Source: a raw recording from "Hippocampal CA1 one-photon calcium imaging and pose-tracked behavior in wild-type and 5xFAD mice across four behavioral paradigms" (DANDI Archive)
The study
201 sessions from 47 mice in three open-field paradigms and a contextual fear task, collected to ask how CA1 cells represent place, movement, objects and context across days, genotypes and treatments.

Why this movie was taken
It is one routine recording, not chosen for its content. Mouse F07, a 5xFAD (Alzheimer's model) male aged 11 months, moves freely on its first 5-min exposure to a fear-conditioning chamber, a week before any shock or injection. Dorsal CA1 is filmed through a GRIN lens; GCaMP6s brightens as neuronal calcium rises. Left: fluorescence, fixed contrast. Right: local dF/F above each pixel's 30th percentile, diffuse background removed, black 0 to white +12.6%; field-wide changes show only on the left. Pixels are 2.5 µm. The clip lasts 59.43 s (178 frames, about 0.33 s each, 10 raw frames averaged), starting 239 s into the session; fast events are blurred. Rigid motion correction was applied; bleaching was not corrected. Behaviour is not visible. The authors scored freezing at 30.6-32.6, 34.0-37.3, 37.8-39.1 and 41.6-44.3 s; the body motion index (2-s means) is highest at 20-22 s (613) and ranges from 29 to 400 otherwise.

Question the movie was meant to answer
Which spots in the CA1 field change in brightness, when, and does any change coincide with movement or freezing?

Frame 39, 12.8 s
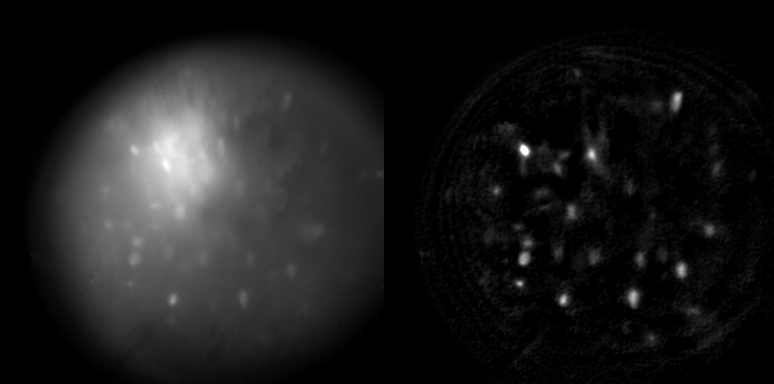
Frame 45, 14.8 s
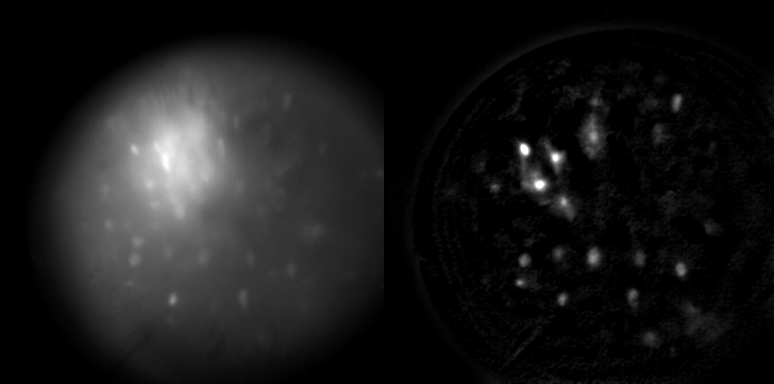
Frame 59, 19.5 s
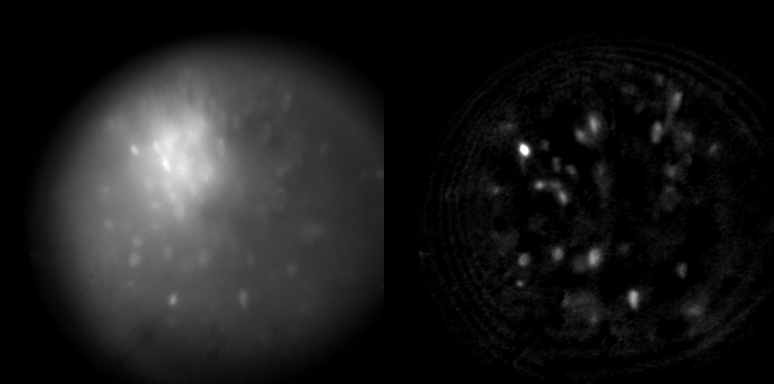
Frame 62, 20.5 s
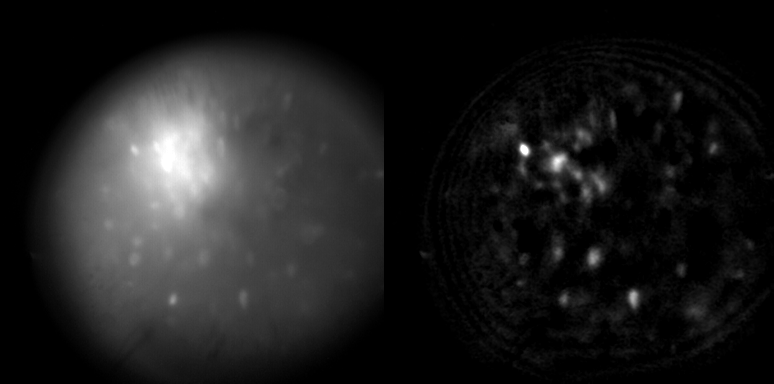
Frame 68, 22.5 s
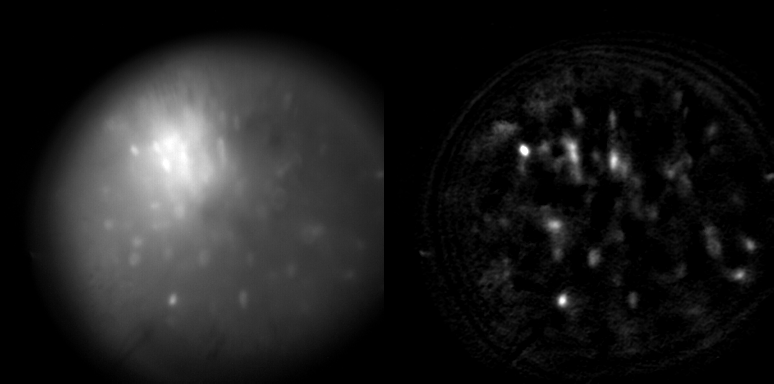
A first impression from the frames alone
Two nearby cells trade places twice in slow, near-reciprocal activity. Seen: the lower cell is strong early, weak or absent at about 15-20 s, strong again at about 21-36 s, and gone by about 40 s. The small cell to its upper left is absent at 0-3 s, emerges by about 8 s, is clear at 10-19 s, vanishes by 21.8 s, and is back from about 39 s to the end. The two swap at about 14 s, 20 s and 39 s, each over seconds. The notes describe these cells separately and do not mention the reciprocity. Inference: they may belong to alternating ensembles, have opposite spatial or state tuning, or be linked by inhibition. The strongest competitor is a slow focal or tilt change, because the border is displaced at 14.1-17.5 s and from 39.6 s. However, the small cell rises by about 8 s, before the first displacement.

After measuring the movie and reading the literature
Two opposite spots follow one field-wide drift
In one mouse's hippocampus, two spots 115 µm apart brighten and dim in opposition over tens of seconds, but most of this opposition is shared with a slow drift across the imaged field, whose cause (brain activity or optics) is unsettled.

The tests that would settle the biology could not be run: the full 5-min session, the mouse's position, demixed traces and an independent focus measure. What follows rests on one pair in one 59-s clip.

The first reader saw two cells trading places. The pattern is there. The lower cell (A) and a small cell (B) 115 µm away are opposed, r = -0.80 in dF/F and -0.84 in the fluorescence panel, crossing near 11-15, 20 and 40 s.

Part of it is display. A never falls silent: it keeps about 60% of its peak amplitude and looks absent because each pixel's 30th percentile is subtracted. The field also brightens and dims as a whole, nearly multiplicatively (r = 0.95). Half or more of A's drop at 14-15 s, one of the named swaps, is this dimming. B does appear from almost nothing.

A slow opposition remains after correction, r = -0.72 to -0.79. It is not unusual here: 34 of 1,830 pairs are more negative, and a circular shift gives p = 0.062 for this hand-picked pair.

The key test used 58 other spots. Their first component correlates -0.84 with A and +0.83 with B; given it, the pair's correlation falls to -0.09. Shifting A and B together against that component leaves -0.82 to -0.69, and 0 of 148 shifts match, so the loss is not just harsh conditioning. Distant spots alone give +0.13. A planted private link of equal size would have been detected. Against this, the partial correlation is -0.43 without gain correction, -0.22 with another correction and -0.40 after removing geometry, and a weak private link could be missed. So the shared mode explains most, not certainly all, of the opposition.

What drives the mode is untested. It tracks apparent magnification (-0.80) and field brightness (-0.74), which suggests an optical part. Simple defocus is disfavoured for A: blurring that costs it 25-33% of amplitude would visibly widen it, and its width is constant. Alternating groups of cells or place signals are not excluded. Motion and freezing do not explain it. The sign of fast correlations and the lag depend on normalisation, so neither supports or refutes inhibition.

In the same mouse about a month later A again varied slowly, with no detectable B: 0 of 1 for the pair. Strong opposition over all pairs exceeds shuffles in 3 of 5 other movies, but never among near pairs.

The record does not mention this, and no source paper was found. The nearest paper opened, PMC9209472, already shows CA1 cells of opposite sign; PMC5871355 warns of shared background shaping correlations. Little is left as new.

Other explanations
1. Pure focus or tilt change. For: the mode tracks magnification; geometry plus gain explain R2 0.74 of B (shift-null 95th percentile 0.54). Against: A's R2 of 0.62 does not exceed its null (0.64); partial r after geometry and gain is -0.55; A's widths stay at 2.8-2.9 x 3.7-3.8 px, while the blur control that cuts its amplitude by 25-33% widens it to 3.6-3.9 x 4.2-4.5; a neighbour of B at 137,241 varies only 9%. Sole cause about 10%; a contributor about 50%.
2. Brightness gain plus display baseline alone. For: explains half or more of A's fall at 14-15 s and its apparent absence. Against: opposition survives two gain corrections and B rises while the field dims. Sole cause about 5%.
3. Alternating ensembles or opposite place/state tuning. For: several spots at each pole, A's constant width, seconds-long rises. Against: no position data; motion and freezing unrelated; two cycles. Not excluded, about 30% as the main source of the mode.
4. Direct inhibition between A and B. For: the uncorrected fast r is -0.47. Against: it vanishes with either gain correction, and the pair is largely explained by distant spots; A wanders in another session without detectable B. Under 5%.
5. Chance among slow traces: circular p 0.062 for a chosen pair; cannot be excluded, about 20%. Probabilities overlap because causes can combine.

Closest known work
Nearest: PMC9209472 (opened at passages). CA1 calcium imaging finds cells positively and negatively correlated with speed (CAMK2A 13.8% and 32.4%; VGAT 33.8% and 14.6%). Same: opposite-signed cells coexist in CA1. Different: tuning to speed in many animals; our pair is unrelated to motion. What is left as new: only that this one pair, in one clip, follows a slow mode of unknown cause.
PMC5871355 (opened at passages): one-photon background exceeds cell signals, and errors in removing it give artificially high correlations between nearby cells. Same: shared field signal shapes pair correlations. Different: positive correlations, nearby cells.
PMC12405281 (opened at passages): 5xFAD CA1 imaging in fear conditioning; network measures, no opposing pairs in the passages read.
PMC7318612, PMC12214772, PMC13309282: search summaries only; axial-motion artefacts, brain-motion confounds, and non-overlapping CA1 ensembles in fear learning.

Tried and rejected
Residual x-y motion: 0.25 px or less. Saturation: none in the left panel at A, B or C. Cross-talk from C: its events at 6.4, 28.2 and 41.3 s do not match the swaps and it half-decays in 1.3 s. Simple defocus of A: widths constant, with a blur control that does widen. Scratch-line contrast as a focus gauge: |r| 0.16. Motion and freezing: no relation. A first displacement script failed and was rewritten. Dropped after checking: that fast changes are positively correlated and that B leads A by 2-3 s, since both depend on normalisation. Dropped: that geometry explains an unusual share of A (within its shift null). The raw circular-shift result (1/178) weakened to 0.062 after gain correction.

Can the processing have made it? In part: the percentile baseline makes A look absent, additive background subtraction turns field dimming into a dip at a bright spot, and both are shown. Ten-frame averaging cannot create a 20-s opposition but hides fast events. A 59-s excerpt with two cycles makes large chance correlations likely. B's appearance is present in the unprocessed-contrast left panel.

